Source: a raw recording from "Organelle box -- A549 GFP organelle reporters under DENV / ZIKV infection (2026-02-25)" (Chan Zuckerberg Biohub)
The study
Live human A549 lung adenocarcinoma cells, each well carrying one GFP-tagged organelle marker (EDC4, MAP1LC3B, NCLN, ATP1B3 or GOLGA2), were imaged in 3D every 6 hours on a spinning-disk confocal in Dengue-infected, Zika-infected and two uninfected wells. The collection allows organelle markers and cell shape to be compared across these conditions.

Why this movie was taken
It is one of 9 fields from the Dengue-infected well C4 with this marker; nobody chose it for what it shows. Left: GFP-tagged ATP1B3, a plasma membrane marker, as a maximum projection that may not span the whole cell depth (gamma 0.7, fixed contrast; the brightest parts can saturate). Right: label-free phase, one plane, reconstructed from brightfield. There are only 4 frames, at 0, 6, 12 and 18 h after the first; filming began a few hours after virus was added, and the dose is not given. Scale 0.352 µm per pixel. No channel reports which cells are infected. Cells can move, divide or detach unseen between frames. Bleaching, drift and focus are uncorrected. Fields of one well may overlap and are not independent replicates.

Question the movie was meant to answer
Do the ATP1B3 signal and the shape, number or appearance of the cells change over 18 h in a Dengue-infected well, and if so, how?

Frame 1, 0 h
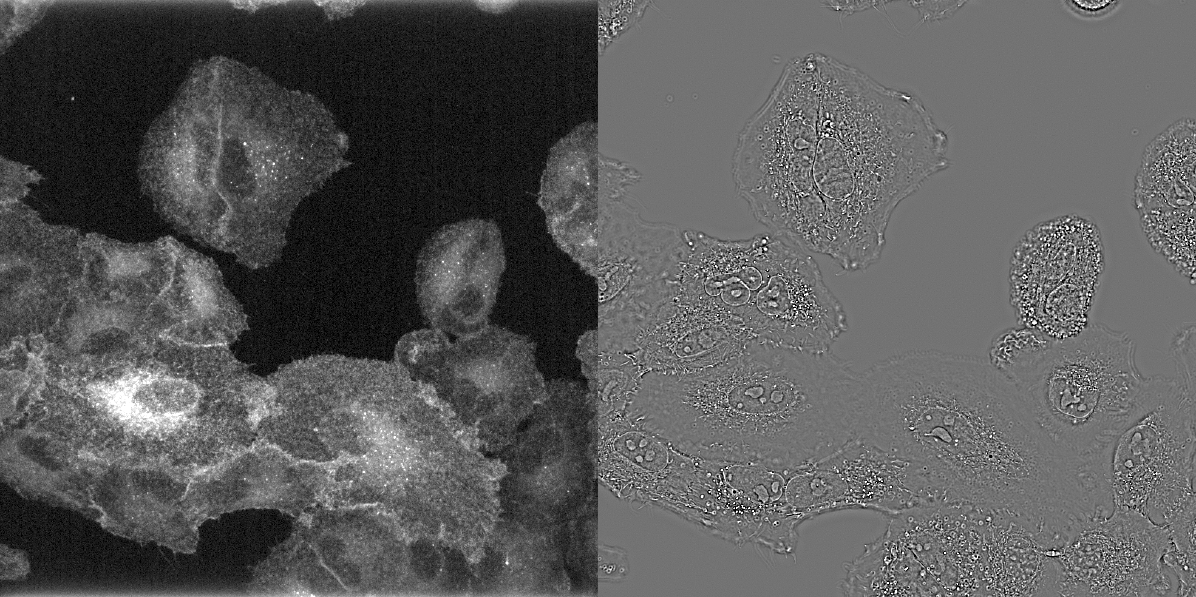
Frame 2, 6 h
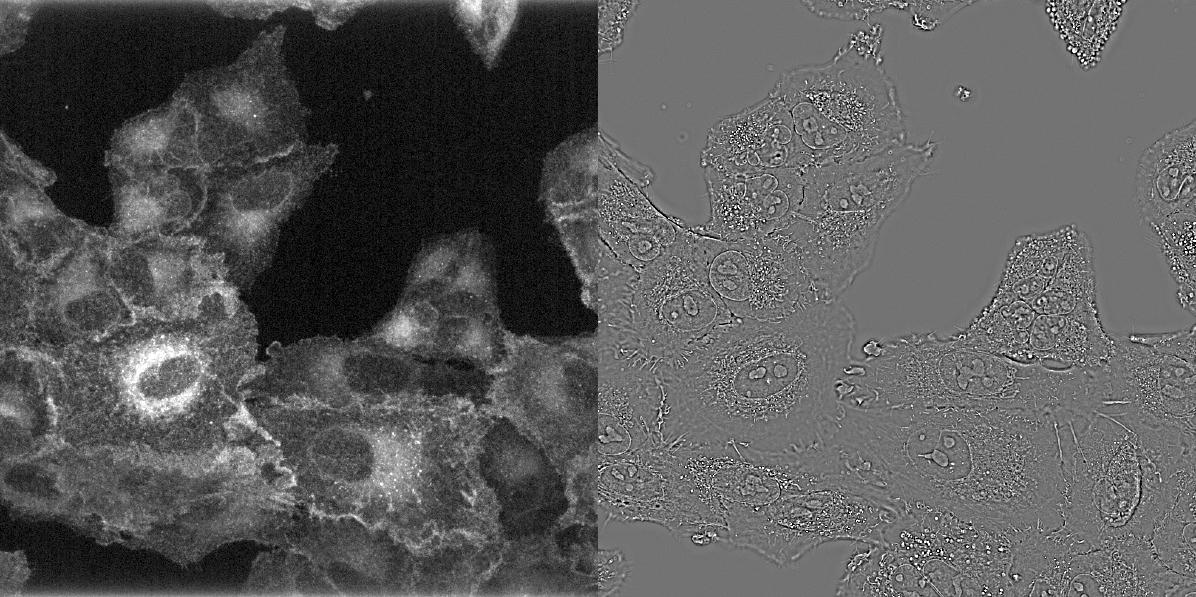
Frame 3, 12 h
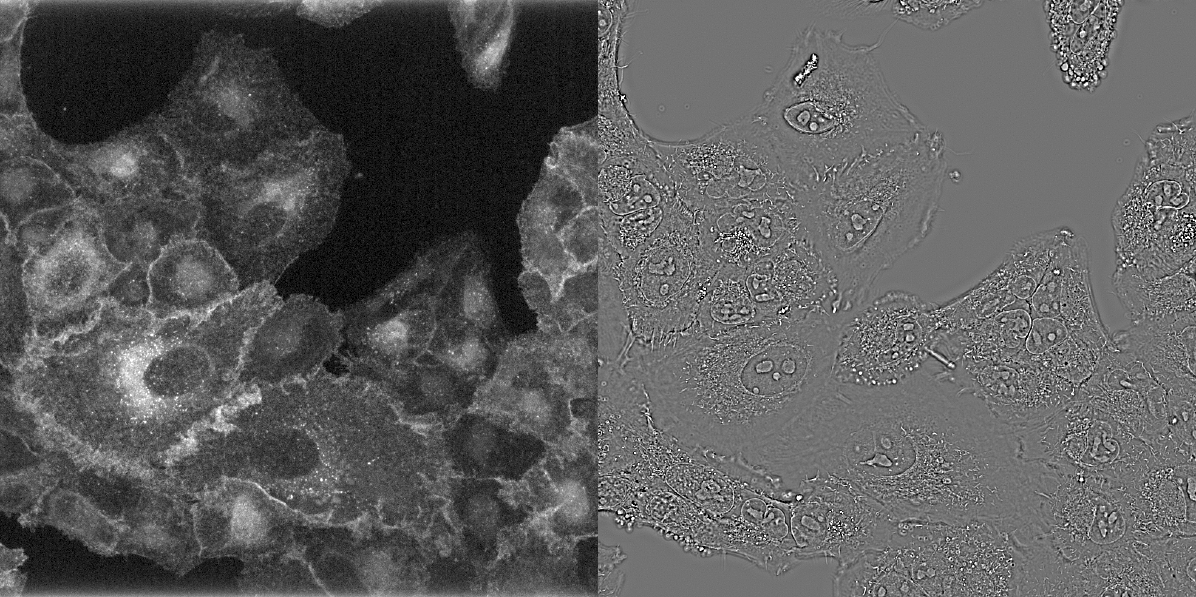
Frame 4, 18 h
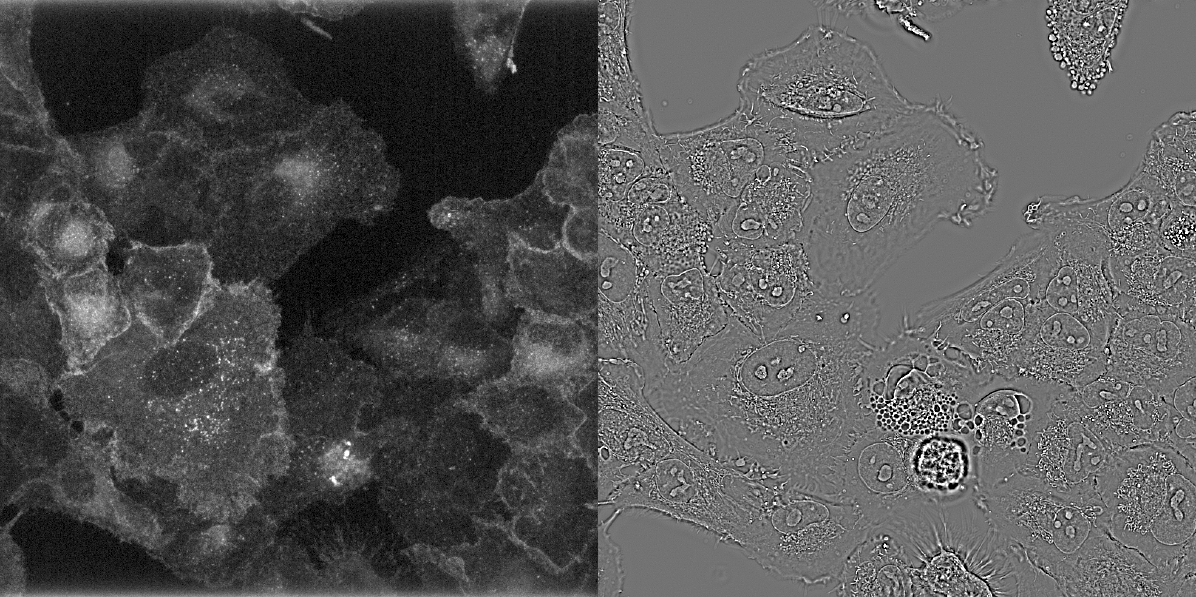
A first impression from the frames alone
Two adjacent cells fill with honeycomb vacuoles that carry little ATP1B3. At 18 h two cells are packed with large phase-visible vacuoles pressed against the nucleus; neither was vacuolated at 12 h. ATP1B3 does not outline the vacuoles, so they are probably swollen internal compartments rather than infolded plasma membrane. Zika is known to vacuolate human cells through ER-associated swelling; the same route for Dengue in A549 is only a guess. Similar vacuoles occur in another field of this well and were not found in three uninfected fields. If the cells are sisters, which is likely but unseen, the state may be inherited from an infected or stressed parent.

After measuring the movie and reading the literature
Bubble-filled cells appear late after dengue exposure
By 18 hours two neighbouring cells in one dengue-exposed field had filled with fluid-looking bubbles not seen 6 hours earlier; cells with larger bubbles appeared in one of two other dengue fields and one Zika field, and in neither of two uninfected fields, but the cause is untested.

What is missing comes first: no test here shows that these cells were infected, what the vacuoles are made of, or that the cells are sisters. Viral antigen, ER and endosome markers, and replicate wells are unavailable.

What is seen is solid. At 18 h two neighbouring cells have cytoplasm crowded with fluid-looking cavities: 150 dark, bright-rimmed blobs in the two-cell box against 6 at 12 h, at over six times the density elsewhere in that frame. The honeycomb pitch is near 1.8 µm, and a clear arc lies over each nucleus. No cell in the 12 h field looks like this, so the state arose within 6 h or the cells moved in; neither could be traced.

The ATP1B3 claim is only partly right. No honeycomb outline is resolved in the left cell, but the rim contrast leans weakly positive (z 1.7) and the test sees only fairly strong outlines: 5 added units give z 3.4, 12 give z 5.7. Both cells are dim anyway. One larger vacuole group is a dark hole bordered by bright signal on two sides, either the cell junction or vacuole membrane. The maximum projection and image reduction could blur or hide a rim, so a surface-derived origin is not excluded. Projection cannot have produced the phase vacuoles, which come from one reconstructed plane; six-hour sampling can make a slower or migrating change look sudden.

Larger vacuoles appear in one of two other Dengue fields and one of one Zika field, and in neither of two uninfected fields; the fine honeycomb repeats in none of five. With labels hidden, 0 of 18 uninfected tiles were scored vacuolated, though I had seen the fields before. Two automatic detectors failed to support recurrence in Zika. Three of four exposed fields against none of two, one well per virus, proves nothing statistically. Vacuolated cells often lie near a round, probably dying body, but some round or refractile bodies in DENV_8 have no definite vacuolated neighbour.

The best account is late cytopathic vacuolation, perhaps of ER and nuclear envelope. Zika does this in human cells, the nearest known result I opened (also 23). Dengue activates the ER stress response in A549 and vacuolates monocytes. Swollen macropinosomes or endolysosomes are nearly as plausible, and ordinary cell death is not excluded. No source paper exists. I found no Dengue epithelial example, which is weak evidence. The NCLN wells and a fully blinded count over all 35 ATP1B3 fields would decide most of this.

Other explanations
Vacuole identity (with ER/nuclear envelope at about 45%): macropinosome or endolysosome swelling, about 35%; other or mixed, about 20%. For macropinosomes: fluid-looking vacuoles, bright ATP1B3 bordering the big vacuole group and a weak positive rim contrast; a sphingolipid drug vacuolates A549. Against: no clear honeycomb rim, though the test is weak and matured endosomes may lose ATP1B3 (inference).
Cause (with virus association at about 60%): spontaneous death, stress or imaging damage, about 30%. For: vacuolated cells adjoin a round, probably dying body in main, DENV_8 and ZIKV_3. Against: 0 of 18 uninfected tiles at 18 h; rare events could be missed.
Response to, or uptake from, the adjacent dying cell, about 10%. Against: round or refractile bodies elsewhere in DENV_8 (tiles 22 and 53) lack definite vacuolated neighbours. The round body in the main field has dark cavities itself and may be a later stage; unseen.
Lipid droplets or phase/focus artefact, under 5%: contrast is opposite to nucleoli, nearby cells are sharp, and mean phase is stable at 114.8-114.9.
Sister cells inheriting the state: untested; no division seen and predecessors untraced.

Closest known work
Nearest opened: PMC6971992, review: Zika causes extensive ER-derived vacuoles, seen by time-lapse and EM, ending in paraptosis-like death; similar look, different virus, origin shown there and not here. Its primary source, PMC5470047 (Monel 2017), could not be opened. PMC7508361 (opened): Zika in human myoblasts, vacuolation by EM at 48 h. PMC8121593 (opened): Dengue exposure vacuolates blood monocytes (82.5% against 24.1% mock, 24 h), tied to TNF-alpha; same virus, different cell, fixed stain. PMC2045667 (opened): Dengue activates the unfolded-protein response in A549; passages searched had no vacuole, dilation or swelling. PMC13288479 (opened): Zika and West Nile in A549, clustered replication vesicles; no vacuole passage returned. PMC9267113 (opened): drug-induced vacuoles in A549, no virus. PMC4042264 (opened): flavivirus stress review; only autophagic vacuoles matched. PMC7697661 (not opened; abstract): vacuoles in Zika-infected neural progenitors. Left as new, if virus-caused: live appearance within 6 h in Dengue-exposed A549.

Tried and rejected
Dark-blob counts do not separate conditions cleanly: 18 h maximum local density 37 (main), 16 and 31 (Dengue), 32 (Zika), 14 and 12 (uninfected), but the Dengue and Zika highs partly reflect dying bodies. The strict detector went against recurrence: DENV_8 7 and ZIKV_3 6, no higher than uninfected 8; it misses large polygonal vacuoles and picks granular cells. An enclosed-compartment detector found 1 object in main and 2 in DENV_8 at 18 h and none elsewhere, but missed the obvious ZIKV_3 vacuoles and most in main, so its negatives do not count. Recurrence therefore rests on visual scoring, repeated with labels hidden. The best of 121 registration offsets raised ATP1B3 rim contrast to 2.4 and was not used. Uninfected candidates were granular or blebbing cells, a dividing cell and a gap. DENV_6 could not be opened. Only two of the reader's three uninfected fields' worth of evidence could be tested, and they may not be the same fields.

